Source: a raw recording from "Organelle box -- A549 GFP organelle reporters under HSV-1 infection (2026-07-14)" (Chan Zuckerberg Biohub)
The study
Live A549 human lung adenocarcinoma cells, each well carrying one GFP-tagged organelle marker, were left uninfected or infected with mCherry-tagged herpes simplex virus 1 (HSV-1) at MOI 3 and imaged on a spinning-disk confocal every 3 hours.

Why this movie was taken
It is one uninfected control field (well A1) of 16 control and 32 infected fields filmed with this marker, for comparison with infection. Four panels show the same field. Top left: GFP-tagged NCLN, an endoplasmic reticulum marker, as a maximum projection that may not span the cells' whole depth. Top right: label-free phase, one plane. Bottom left: the virus's mCherry channel, one plane; no virus was added to this well. Bottom right: Hoechst (DNA), one plane. Seven frames, at 0 to 18 h after virus was added to the infected wells; cells can move, divide or detach unseen between frames. 0.351 µm per pixel. Fluorescence is shown with gamma 0.7 and fixed contrast, and the brightest parts can saturate. Bleaching, drift and focus are not corrected. Nobody chose this field for what it shows, so it may be uneventful.

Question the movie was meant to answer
Without virus, how do the ER reporter, the nuclei, and the cells' shape and number look over 18 h, and does any of them change?

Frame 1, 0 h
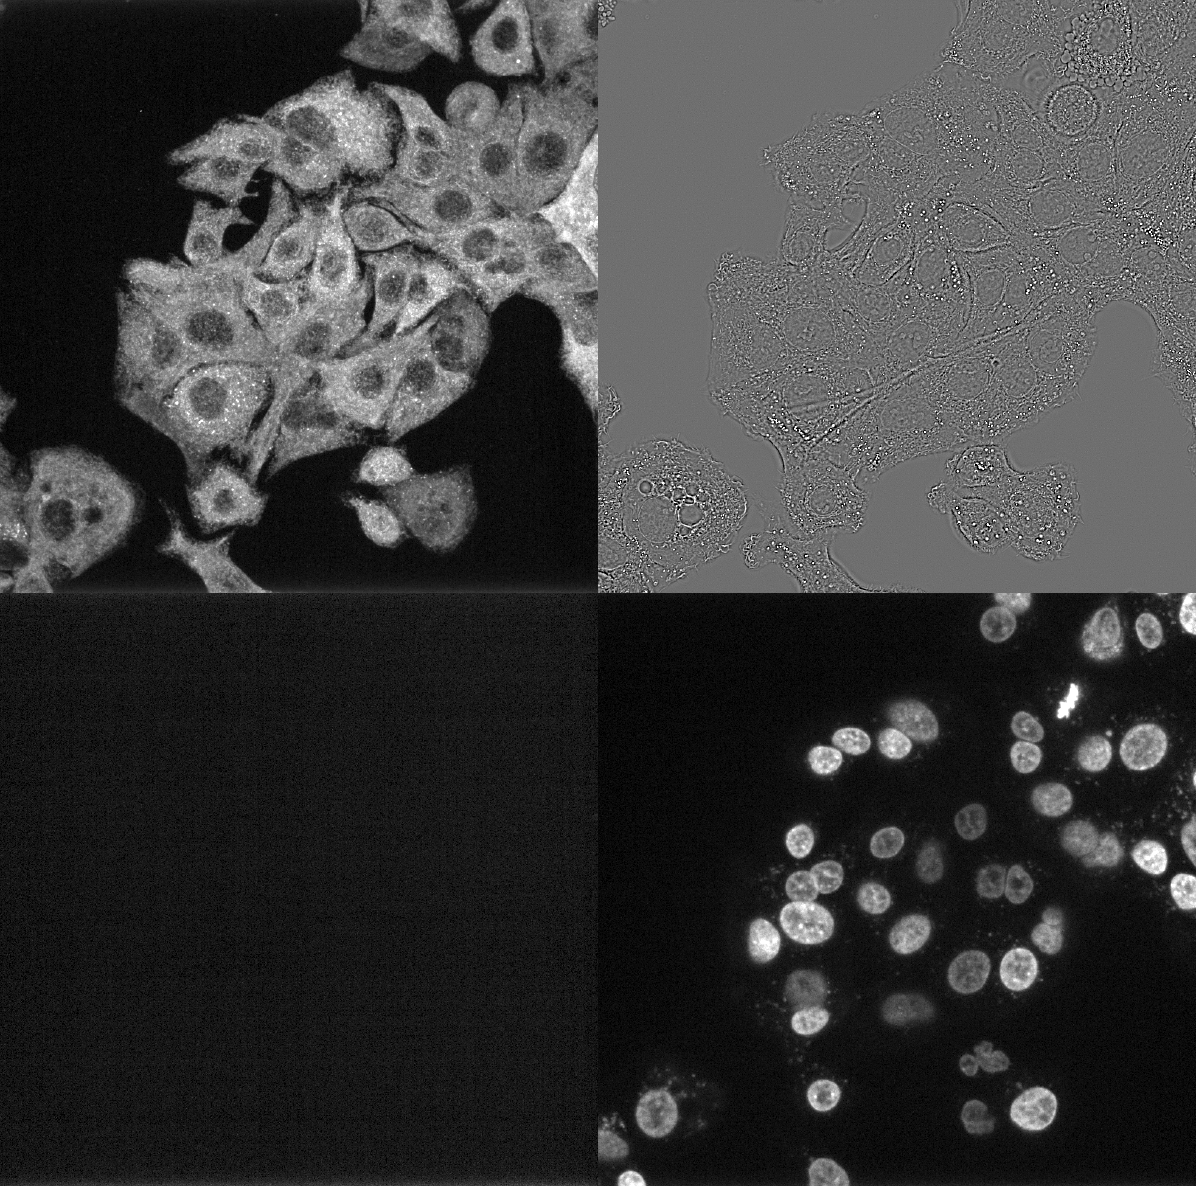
These A549 cells are lung adenocarcinoma cells that grow as a spread epithelial sheet, and here they form one cohesive island with open substrate around it and a few cells apart. NCLN (nicalin) is an ER membrane protein known from other work to join a complex at the translocon, where multi-spanning membrane proteins are made [PMC7505659], so its GFP tag reports where ER membrane lies. HSV-1 replicates in the nucleus and uses host membranes to make its glycoproteins and envelope; this well shows what the ER and nuclei do without it.

The cells look attached and proliferating. NCLN fills the cytoplasm, is weak over nuclei and traces a rim around some of them, as expected for ER continuous with the nuclear envelope. Its level varies between neighbours, and one cell in the island carries bright puncta, perhaps dense ER or vesicles. Most of the 46 or so nuclei are smooth ovals, and near the top a rounded cell holds condensed chromosomes in a bar, a metaphase plate seen edge-on. Not every cell is ordinary: one large separate cell contains vacuoles that exclude NCLN, a cell at the island's right margin has a two-lobed nucleus, and two small cells below the island have lobed or fragmented nuclei, possibly from faulty division or early death. The mCherry channel shows only background, consistent with no virus.

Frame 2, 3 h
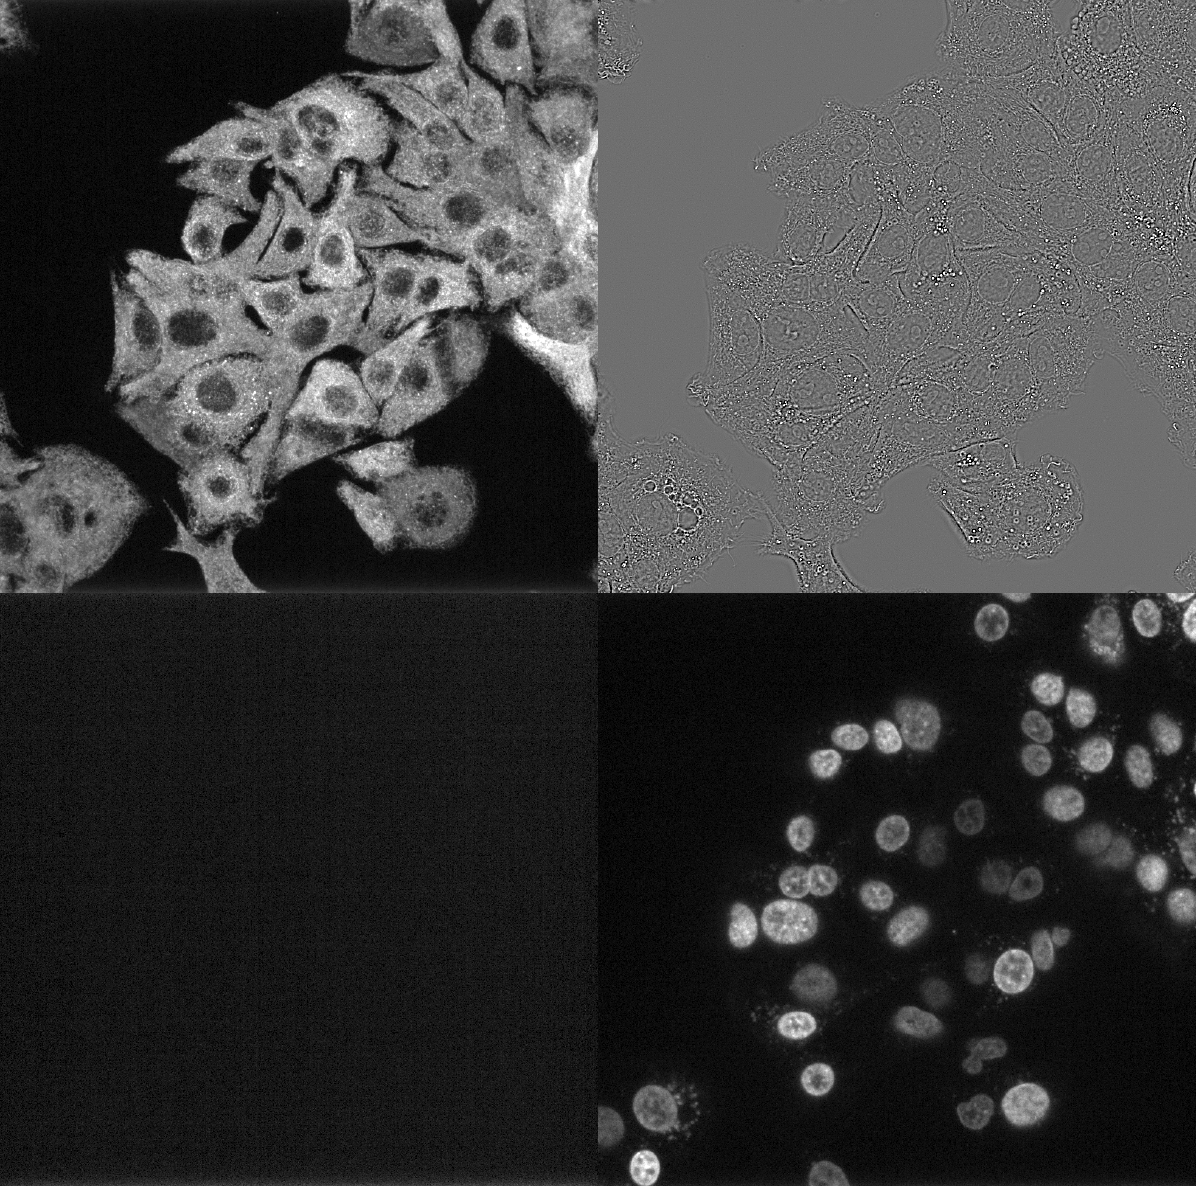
These cells are cycling normally, and the metaphase cell has finished dividing: two similar oval nuclei now lie where the plate was, in cells already flattened back into the sheet. So anaphase, cytokinesis, nuclear envelope re-formation and respreading all fit within 3 h. Two more divisions probably passed unseen, because a large nucleus near the right edge and another in the lower island have each been replaced by two smaller ones, although migration could also bring neighbours in.

The sheet is also being remodelled. Clefts between cells have shifted, and an NCLN-rich cell now extends into the bay at the island's right side. The two small cells with lobed nuclei have stayed attached and spread, so early death now looks less likely than faulty division. NCLN remains cytoplasmic, with puncta persisting in the same cell. Its darker exclusion from many nuclei may reflect a different depth range rather than ER reorganisation. mCherry stays at background.

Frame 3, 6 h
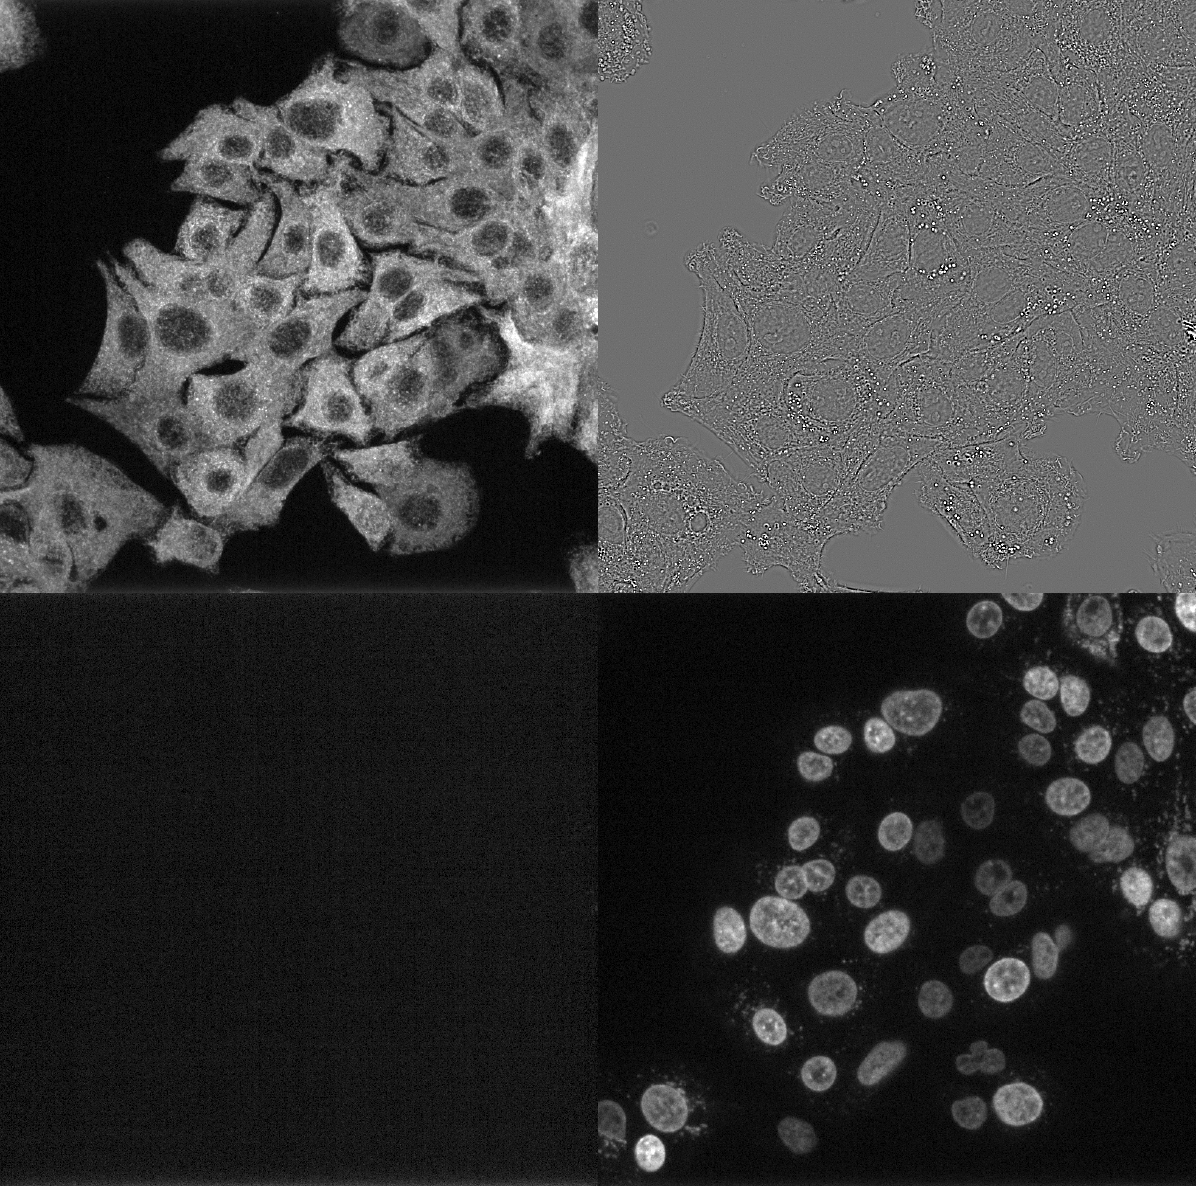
The island is spreading and remodelling by collective, protrusive migration, with no mitotic figure in this frame and about as many nuclei as at 3 h. The NCLN-rich cell at the bay has turned its narrow extension into a broad, ragged front, probably through actin-driven protrusion and new adhesions. The small lone cell below has moved up between the island and the vacuolated cell, and the island's outer margin has advanced as concave arcs between pointed corners, suggesting tension between anchorage points. Two gaps near the upper margin have largely closed while another has opened lower down. A cell partly hidden beneath its neighbour has slid to the lower edge, its nucleus now elongated, probably along the cell's axis.

One small cell's nucleus is still multilobed but the cell remains attached, again favouring faulty division over death. NCLN remains cytoplasmic; the bright puncta have faded, and the vacuoles look smaller, though focus may contribute. mCherry stays at background.

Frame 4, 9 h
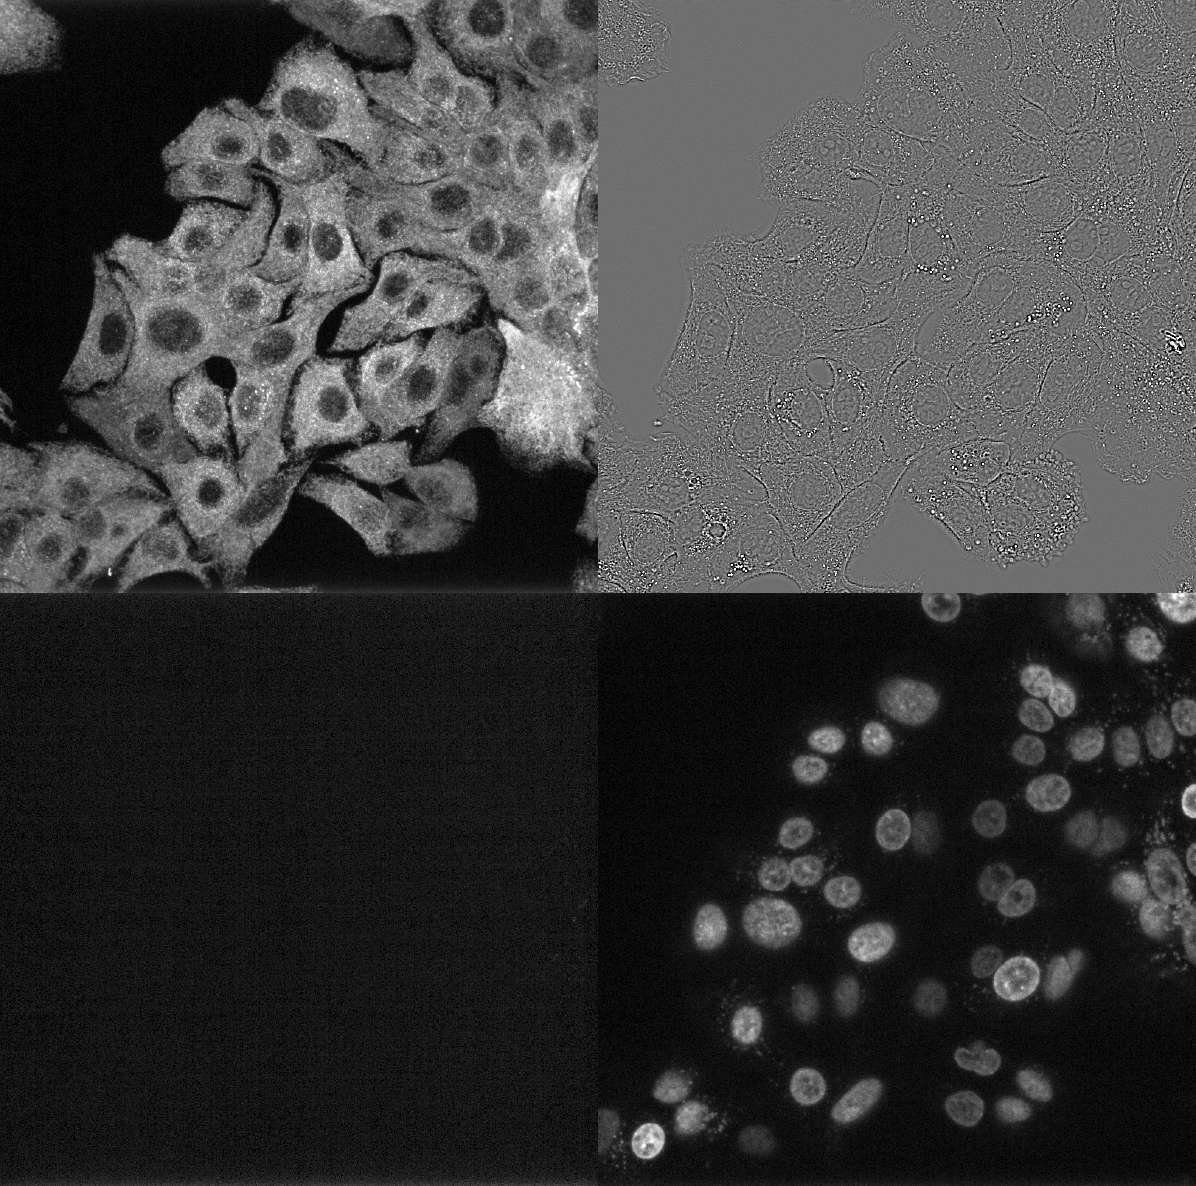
These cells are still proliferating: three large nuclei have each been replaced by two smaller ones since 6 h, all probably completed divisions, since no mitotic figure was caught. In the lower island, the two daughters have rounded, separate cell bodies with a cleft between them. The slit above them has become a round hole, probably because mitotic rounding and neighbour tension pulled on it. NCLN puncta are brighter in one daughter, perhaps from unequal inheritance of ER or vesicles, or only from depth. The large cell below the island has split along a visible boundary. The vacuolated cell's nucleus has also become two; if it divided, its vacuoles were not a sign of failing health.

The NCLN-rich cell has spread its ragged front into a broad fan across the bay. NCLN thins toward the leading edge, as expected if the ER lags behind an actin-rich lamella. The lobed nucleus is now less divided, but its cell remains attached and spread, again arguing against apoptosis. mCherry stays at background.

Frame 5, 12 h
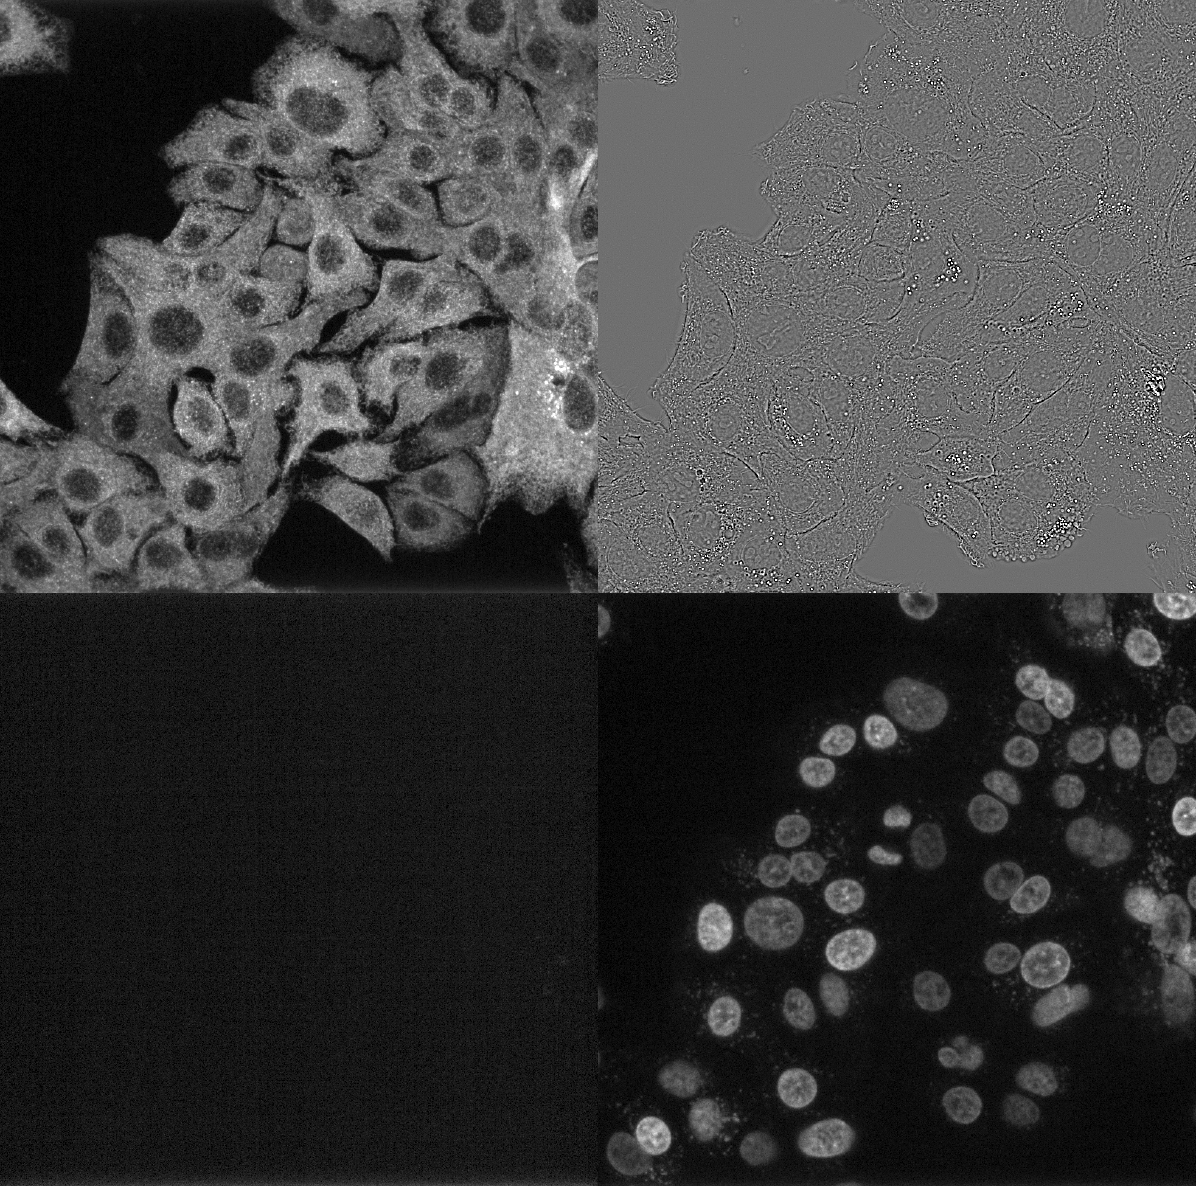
The cells are still dividing, and this frame catches one just leaving mitosis. Beside a dim interphase nucleus in the mid-island, a single oval nucleus has given way to two small, compact chromatin masses in two rounded cells. NCLN is not clearly excluded from their centres, as expected in late telophase or very early G1, before the nuclei expand and the cells flatten. To the upper right of this pair, a large nucleus has been replaced by two smaller ones about 23 µm apart, probably from an earlier division, since both are oval interphase nuclei; one of these cells is still rounded behind a cleft while the other has merged back into the sheet.

The NCLN-rich cell has advanced across the bay to meet the small cells below the island. Its granules and bright NCLN puncta have moved forward with it, so its body is following the front. The round hole has shrunk to a crescent as neighbours respread.

The lobed nucleus again shows separate lobes, so its apparent recovery at 9 h was probably rotation or focus; its cell remains attached. NCLN stays cytoplasmic and mCherry at background.

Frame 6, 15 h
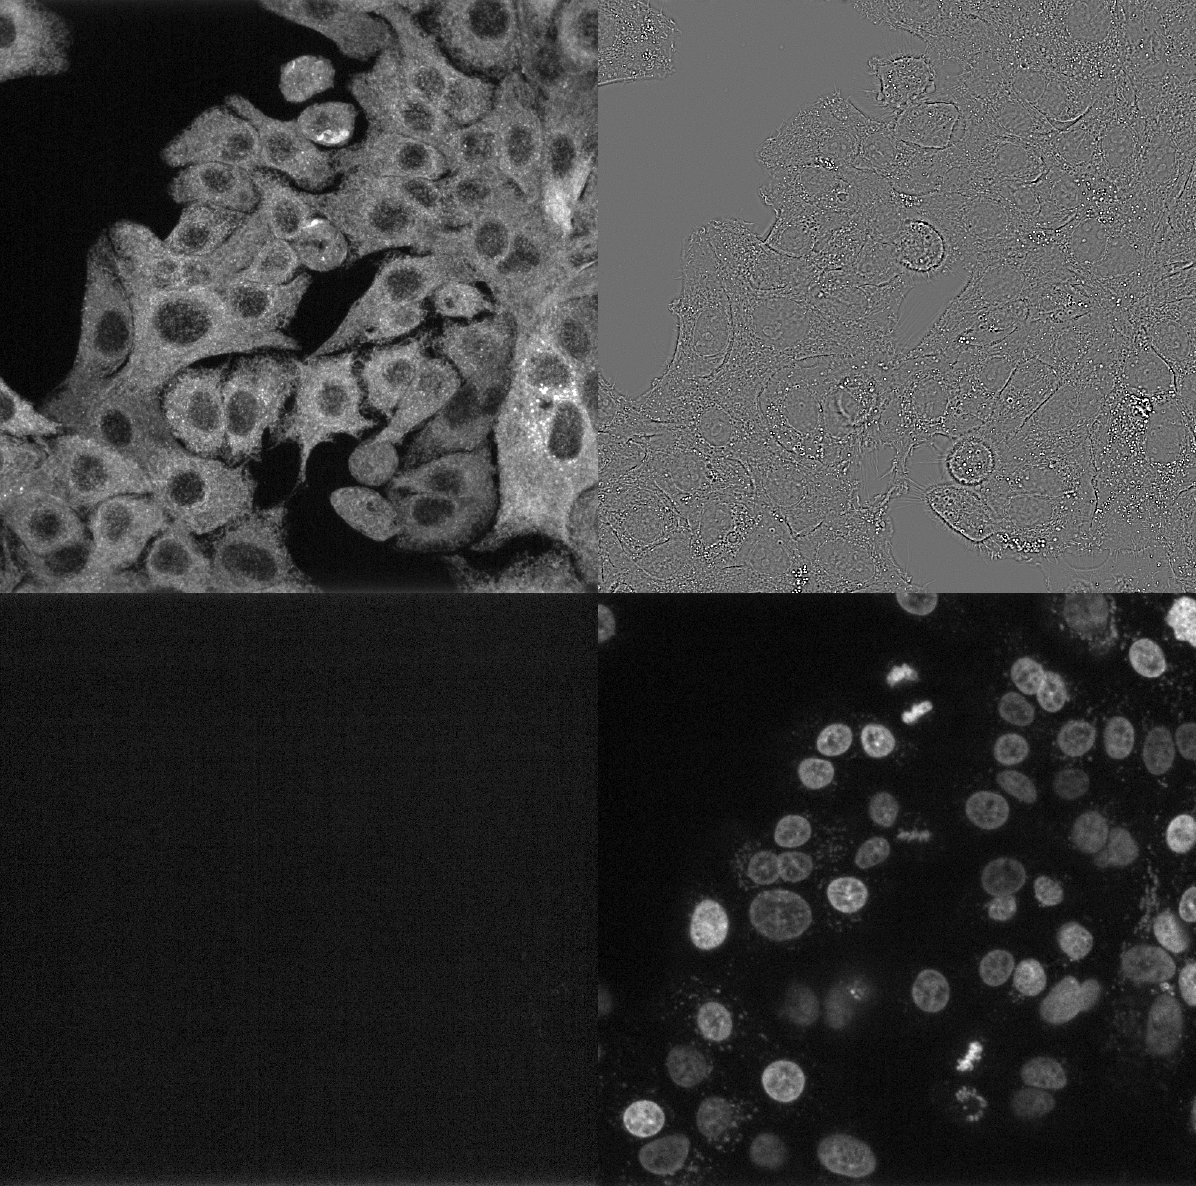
Several cells are in mitosis at once, the most caught in any frame so far. The very large nucleus near the upper margin has become two condensed masses about 14 µm apart in separately rounded cells, probably telophase. The dim mid-island nucleus is now a metaphase plate, and NCLN enters the former nuclear area except for a dark slot around the chromosomes, as expected after envelope breakdown. Dense NCLN patches in this cell and one upper daughter are probably gathered ER membrane. Below the island, one cell has a chromatin ring, suggesting prometaphase. The cell with the lobed nucleus has rounded around a ragged chromatin bar, more like mitosis than apoptosis, so its abnormal nucleus apparently did not stop it cycling. One more rounded body shows in phase over a lower-island daughter, with only blurred bright DNA spots; it could be mitotic, or loosely attached and failing.

The 12 h telophase pair now has expanded, NCLN-excluding nuclei, and two larger nuclei in the right-centre have each probably yielded two. The narrow slit beside the metaphase cell has widened from about 40 to 540 µm², probably because rounding withdrew its spread body while neighbours retracted. The large NCLN-rich cell, now well in view, appears binucleate, with NCLN puncta clustered between its two nuclei. mCherry stays at background.

